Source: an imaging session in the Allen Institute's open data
# A trough in the middle of the visual range: layer 2/3 of one mouse's visual cortex

Fill a screen with drifting bars and make them steadily finer. One would expect activity in the visual cortex to rise to a peak and then fade as the bars become hard to see. In this mouse it fell and then rose again. Coarse bars recruited cells, and so did the finest, but at three of four cortical sites an intermediate width recruited about as few cells as the grey screen between stimuli.

The cortex was not blind to those bars. The few cells that fired still reported their direction, and at the deepest trough a small patch of the same pattern drove nearly four times as many cells as a whole screen of it. The circuit may be holding itself down. The two sides of the trough also behaved differently: coarse bars suited shallow cells and gained from running, while the finest bars suited deeper cells and gained little.

## The circuit and the experiment

Layer 2/3 of primary visual cortex receives visual signals from layer 4 and the thalamus and sends its output to other cortical areas. Its excitatory pyramidal cells excite one another and share inhibition from local interneurons. Between the cell bodies lies the neuropil, a mesh of axons and dendrites. Each cell responds to a small region of the scene, its receptive field, and prefers bars of a certain angle and width. Width is given as spatial frequency, in cycles per degree of visual angle, so higher numbers mean finer bars. Typical preferences in mice lie near 0.04 (Niell and Stryker, 2008).

A 140-day-old female mouse made the calcium indicator GCaMP6f in upper-layer excitatory cells of the Cux2 line. A two-photon microscope followed 847 of them for 68 minutes, about 11 times a second. They lay at four sites, each 400 µm across and imaged at two depths, near 140 and 240 µm. The mouse had no task and was free to run on a disc.

For ten minutes she saw small patches of grating, which revealed receptive fields in 51% of the cells. The sites looked at different parts of the screen and are named for them here: central, upper, upper left and lower left. She then saw 100 full-screen gratings, 15 times each, combining four drift directions (each with its own bar angle), five spatial frequencies (0.02 to 0.32) and five drift rates (1 to 15 cycles per second). Each lasted one second and was followed by a grey gap of 1.25 seconds. She ran during 62% of them and stood still during 33%.

Below, a cell counts as "active" when it produces a large calcium transient, probably a burst of spikes. Judged by those transients, 60% of cells distinguished among the gratings; counting small fluorescence changes too, 89% did. Statements about individual preferences refer to the 306 "reliable" cells whose tuning was strong and repeated across separate trials. All measurements come from this one session. Other work is cited by name.

## Large gratings of middle width recruit few cells

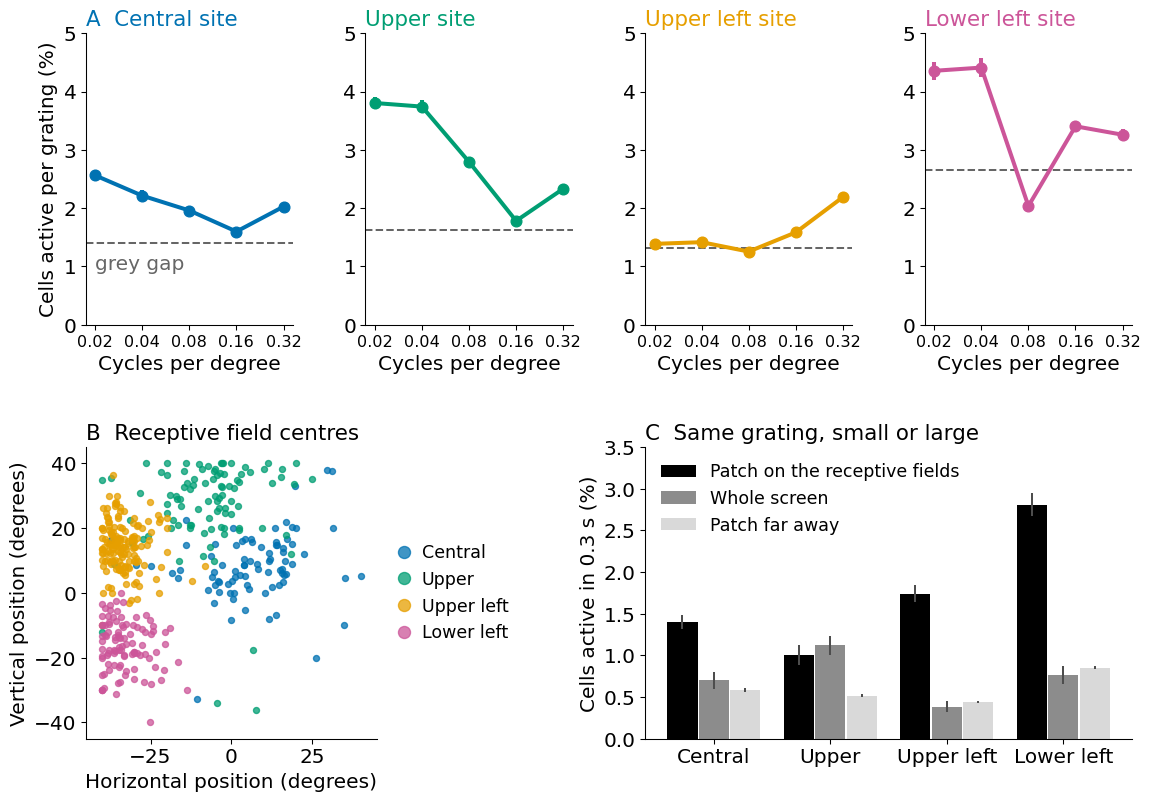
**1. Three of the four sites have a trough inside the tested range.** At the lower left site, the coarsest gratings activated 4.4% of cells, those of 0.08 cycles per degree 2.0%, and the finest 3.3% (panel A). The trough fell below the 2.7% active in one second of the grey gap. At the upper site the sequence was 3.8%, 1.8% and 2.3%, and at the central site 2.6%, 1.6% and 2.0%. The upper left site stayed near its grey level of 1.3% for coarse and middle widths alike and rose to 2.2% for the finest, although its neuropil did dip at 0.08.

The trough lay at 0.16 for the central and upper sites, whose receptive fields were about 30 degrees or more to the right of the others (panel B). All three troughs kept their positions through each third of the grating hour, and the pooled trough appeared both in running and at rest. It was clearest among shallow cells and tended to disappear at the slowest or fastest drift.

The trough is more than a shortage of cells that prefer middle widths. Sixty-one individual cells, drawn from all four sites, were less active at a middle width than for both coarser and finer bars, where chance would give about five. Nor does information vanish there. The cells of a single site identified the drift direction of those gratings on 74 to 93% of trials, or 53 to 88% from large transients alone, against 25% by guessing.

**2. A small patch can drive more cells than the whole screen.** The mapping patches had a spatial frequency of 0.08, so the same grating could be compared at two sizes, though in separate blocks with different timing (panel C). Within 0.3 seconds, a patch on the receptive fields activated 2.8% of cells at the lower left site, and the full screen activated 0.8%. At the upper left site the figures were 1.7% and 0.4%. At both, the full screen did about as little as a patch placed far away. Where the trough lay at 0.16, size mattered less: twofold at the central site and not at all at the upper one. The pattern held when only running trials were compared.

This looks like surround suppression, in which stimulation around a receptive field weakens the response to its centre. In mouse cortex it depends partly on somatostatin interneurons, which pool excitation over a wide area (Adesnik and colleagues, 2012). My guess is that middle widths recruit this pooled inhibition most effectively, whereas the finest bars are a weaker input that partly escapes it. Size was varied at only one width, so this is untested. In keeping with release from inhibition, activity at the upper left site doubled just after gratings of 0.08 ended. The other sites showed no comparably selective rebound.

Fatigue from the earlier patches is a poor explanation, because the trough lasted nearly an hour and at two sites lay at a frequency the patches never contained. Why its position differs between sites is unresolved. The cortex may differ across the visual field, but a flat screen also makes bars look finer towards its edges unless this is corrected.

## A hundred micrometres changes what the cells report

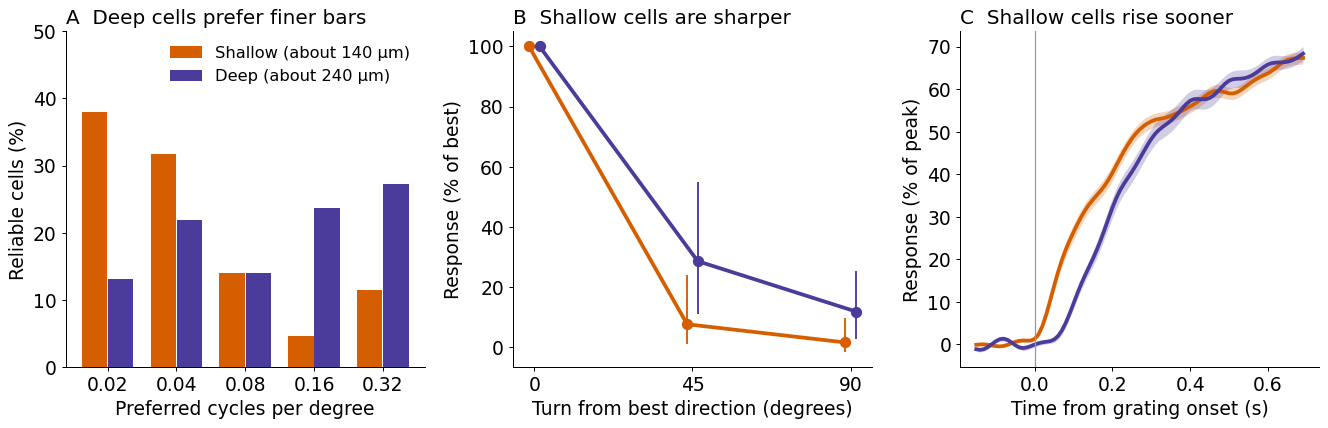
**3. Shallow cells are sharper and tuned to coarser bars.** Only 16% of reliable shallow cells preferred one of the two finest gratings, against 51% of deep cells (panel A). The difference ran the same way at all four sites, though it was smaller when preferences were judged from large transients alone. Turning the best grating by 45 degrees left the median shallow cell with 8% of its response and the median deep cell with 29% (panel B).

Shallow cells also seemed quieter, with a median of 0.5 transients a minute against 1.5. But the deep images yielded fewer cells, 319 against 528, and probably missed quiet ones. Among equal numbers of the most active cells, the difference was only about 1.4-fold.

Greater responsiveness and broader orientation tuning with depth are known, even within layer 2/3 (O'Herron and colleagues, 2020). Here the preferred bar width shifted as well. A plausible reading is that deeper cells, lying closer to the input layer, inherit a wider range of signals, and that shallow cells pass on only what overcomes a higher threshold.

One result goes against a simple relay from deep to shallow. The median shallow cell reached 30% of its peak response at 140 milliseconds, and the median deep cell at 210 (panel C shows averages). A lead of 45 milliseconds remained among cells that preferred coarse bars, but there was no clear lead among those that preferred the finest. Deep transients were also longer, 0.44 against 0.34 seconds, so slower calcium signals could account for some of the lag. The order of the spikes themselves remains open.

## Running and resting are two modes of response

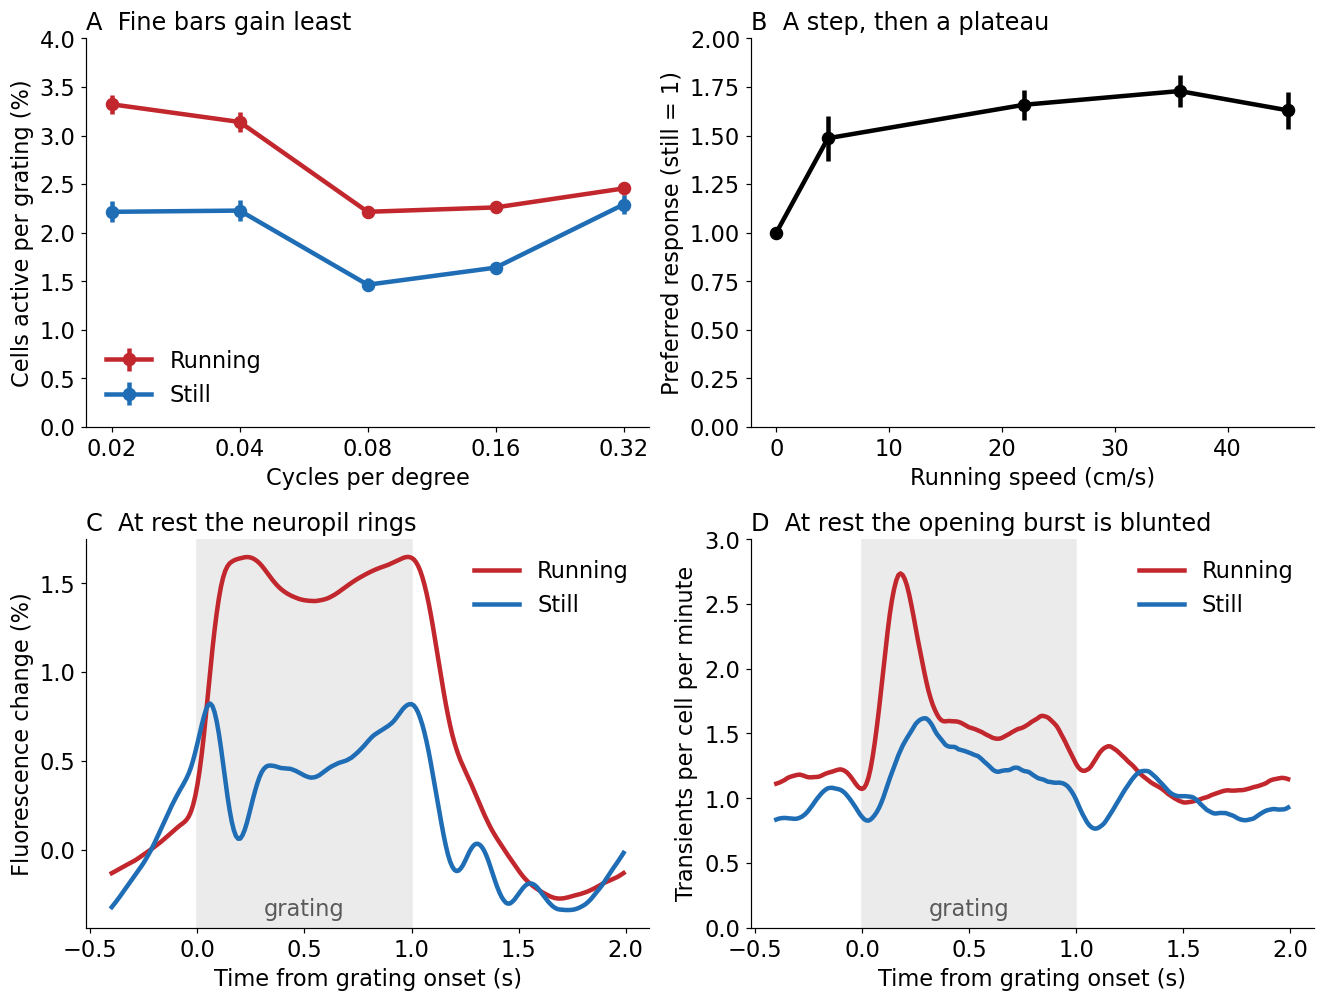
**4. Running acts like a switch and largely passes over the finest bars.** Reliable cells responded 1.7 times as strongly to their preferred gratings when the mouse ran. Most of the gain was present at a walk: it was about 1.5 at 1 to 10 cm/s and 1.6 above 40 cm/s (panel B). Pupil size, a common index of arousal, did not account for it. The gain was still 1.6 between running and still trials with similar pupils, and a wide pupil at rest brought no gain. Activity in the grey gaps hardly changed, at about 1.7% of cells in both states, which argues against an artefact of brain movement.

Running raised the number of active cells by about 35 to 50% for the four coarser spatial frequencies, but by less than 10% for the finest (panel A). The contrast held in every third of the hour. It differs from an earlier report that locomotion particularly favours high spatial frequencies (Mineault and colleagues, 2016). Smearing by eye movements is an unlikely cause, since fine bars recruited more cells, not fewer, on running trials when the eye moved most.

The effect has limits. The lower left site did gain 33% for the finest bars. Cells that preferred those bars gained less than cells that preferred coarse ones, about 1.3-fold against 1.8 to 1.9, but that difference was borderline. The firm result concerns how many cells join in.

Locomotion is known to weaken surround suppression (Ayaz and colleagues, 2013). If the finest bars evoke little suppression, running would have little to remove. That guess links the findings, but running did not fill in the trough, so any such release is partial.

The animal herself treated the two ends of the range differently. Coarse gratings slowed her running by about 4 cm/s and barely changed her pupil. The two finest left her speed alone and shrank pupil area by 8 to 9%. No calibration of the screen was available, so a change in brightness or another display flaw could contribute to the responses to fine bars.

**5. At rest, the neuropil rings briefly and the cells lose much of their opening burst.** In the running mouse, a grating produced a rise in neuropil activity that lasted until it ended. In the still mouse, activity peaked at about 60 milliseconds, collapsed at 190 and recovered by about 310 (panel C; all these times may be a few tens of milliseconds early). The collapse appeared at all four sites, on 75% of still trials against about 30% of running trials. The end of the grating set off two further waves, 0.30 and 0.54 seconds later, a rhythm of about four cycles a second. They were not an echo of the drifting bars, being strongest after gratings drifting at 1 or 2 cycles per second and absent after those at 8 or 15.

Fluctuations at 3 to 5 cycles per second shared by the two depths had three to four times more power at rest, but as part of a broad rise with no sharp peak. The cell bodies showed the same ringing, though much of it may be glow from the neuropil. Their large transients mainly showed a blunted start (panel D). In the first quarter second of a grating, cells produced 2.1 transients a minute during running and 1.1 at rest, and the resting peak came about 0.1 seconds later.

A visually evoked rhythm in this range is known to reduce the responsiveness of mouse cortical neurons (Einstein and colleagues, 2017), and it has been tied to the loop between thalamus and cortex (Nestvogel and McCormick, 2022). The same loop may be the source here. The weaker resting response is not just a scaled copy of the running response: it loses most at the beginning.

## What the cells do when the screen is grey

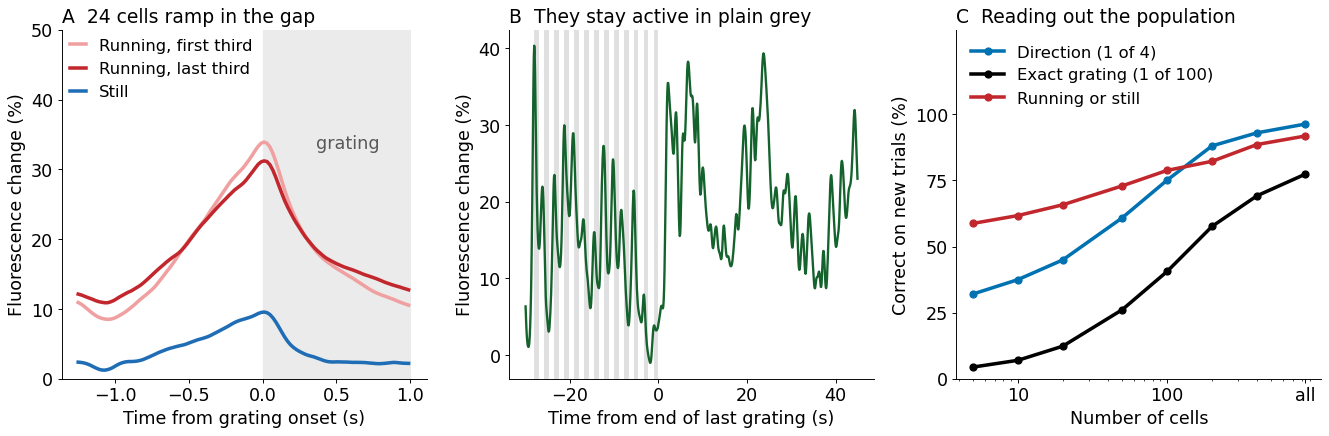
**6. A few cells seem to anticipate the next grating, but are probably recovering from the last.** The 24 cells with the clearest ramps, 10 of them at the central site, grew steadily more active through each gap (panel A). Their rate climbed from 1.7 transients a minute early in the gap to about 12 just before the next grating, which cut it back to 1.7. The ramp was three times larger during running than at rest. Because gratings arrived on a fixed beat, it resembles a prediction.

Three observations argue against learning. The ramp was present within the first 20 gratings. It did not grow over the hour. And when the gratings stopped for good, the group's activity climbed past the moment when the next was due and continued for tens of seconds (panel B). In prolonged grey these cells, 3% of the population, produced about 20% of all transients, against 4% during gratings. About half of the 24 supplied nearly all of that activity.

They are most simply understood as cells that are active on a blank screen, especially during running, and suppressed by patterns, with the suppression taking about a second to wear off. Experiments with varied intervals reached a similar conclusion about ramps in passively viewing mice (Huang and colleagues, 2026). Only one interval was used here, so some contribution from timing cannot be excluded.

**7. A blank screen lowers activity by a third and changes which cells fire.** The session held only about 66 seconds of prolonged grey, mostly after the last grating and nearly all spent running. Cells averaged 1.2 transients a minute in it, against 1.8 during gratings in the same state. The cells that were busy in grey were mostly not those busy during gratings. The rank correlation between the two rates was 0.23, whereas an equally short sample of grating responses predicted the rest with a correlation of 0.76.

At most a faint trace of the visual organisation remained. Within a site, similarly tuned cells fluctuated together in grey with a mean correlation of 0.05, against nearly 0.04 for dissimilar cells. The excess recurred in the short gaps, but in prolonged grey it was marginal once the shared neuropil signal was removed. It would be expected if similarly tuned cells share inputs or connect preferentially, but it is far too small to suggest that the circuit was replaying its grating responses.

## A sparse code that needs hundreds of cells

**8. Each grating is carried by a small, changing set of specialists.** The median cell produced 0.84 large transients a minute. A typical transient raised fluorescence by 87% and lasted 0.39 seconds at half height, and the busiest tenth of cells produced 38% of them. An average grating activated 2.5% of the population, about 21 cells.

The median reliable cell gave more than half its best response to just 3 of the 100 gratings. Halving or doubling the spatial frequency left 18% of its response, while a similar change in drift rate left 50%. Even its best grating produced a large transient on only 47% of presentations. Such narrow, intermittent responses are what a high threshold for bursting would make of broader synaptic input. The indicator exaggerates this by missing isolated spikes.

Numbers make up for the gaps (panel C above). On new trials, a linear readout named the exact grating 14% of the time from 20 random cells, 42% from 100 and 77% from all 847, where guessing gives 1%. Twenty well-chosen cells did as well as 100 random ones. Errors mostly concerned drift rate, which was right on 80% of trials, against 97% for direction and 99% for spatial frequency. The surrounding neuropil did almost as well as the cell bodies, at 74%, but large transients alone still gave 63%, so the cells' information is not merely borrowed from their surroundings.

The same cells revealed whether the mouse was running, with 81% accuracy from 100 cells and 93% from all. Gratings were identified better during running, 86% against 62%. With the two states equally represented in training, the advantage shrank to 65% against 56%.

## What to take from one mouse

In this animal, the number of layer 2/3 cells that fired was a poor guide to what the layer conveyed. A whole screen of bars could leave that number at its grey-screen level while changing which cells were active, and their identity carried the message. My guess is that cortical inhibition links the trough, the advantage of small patches and the ramps, but no inhibitory cell was recorded, and the suppression could be inherited from the retina or thalamus. The proposal makes a clear prediction: shrinking the gratings, or silencing somatostatin cells, should fill in the trough.

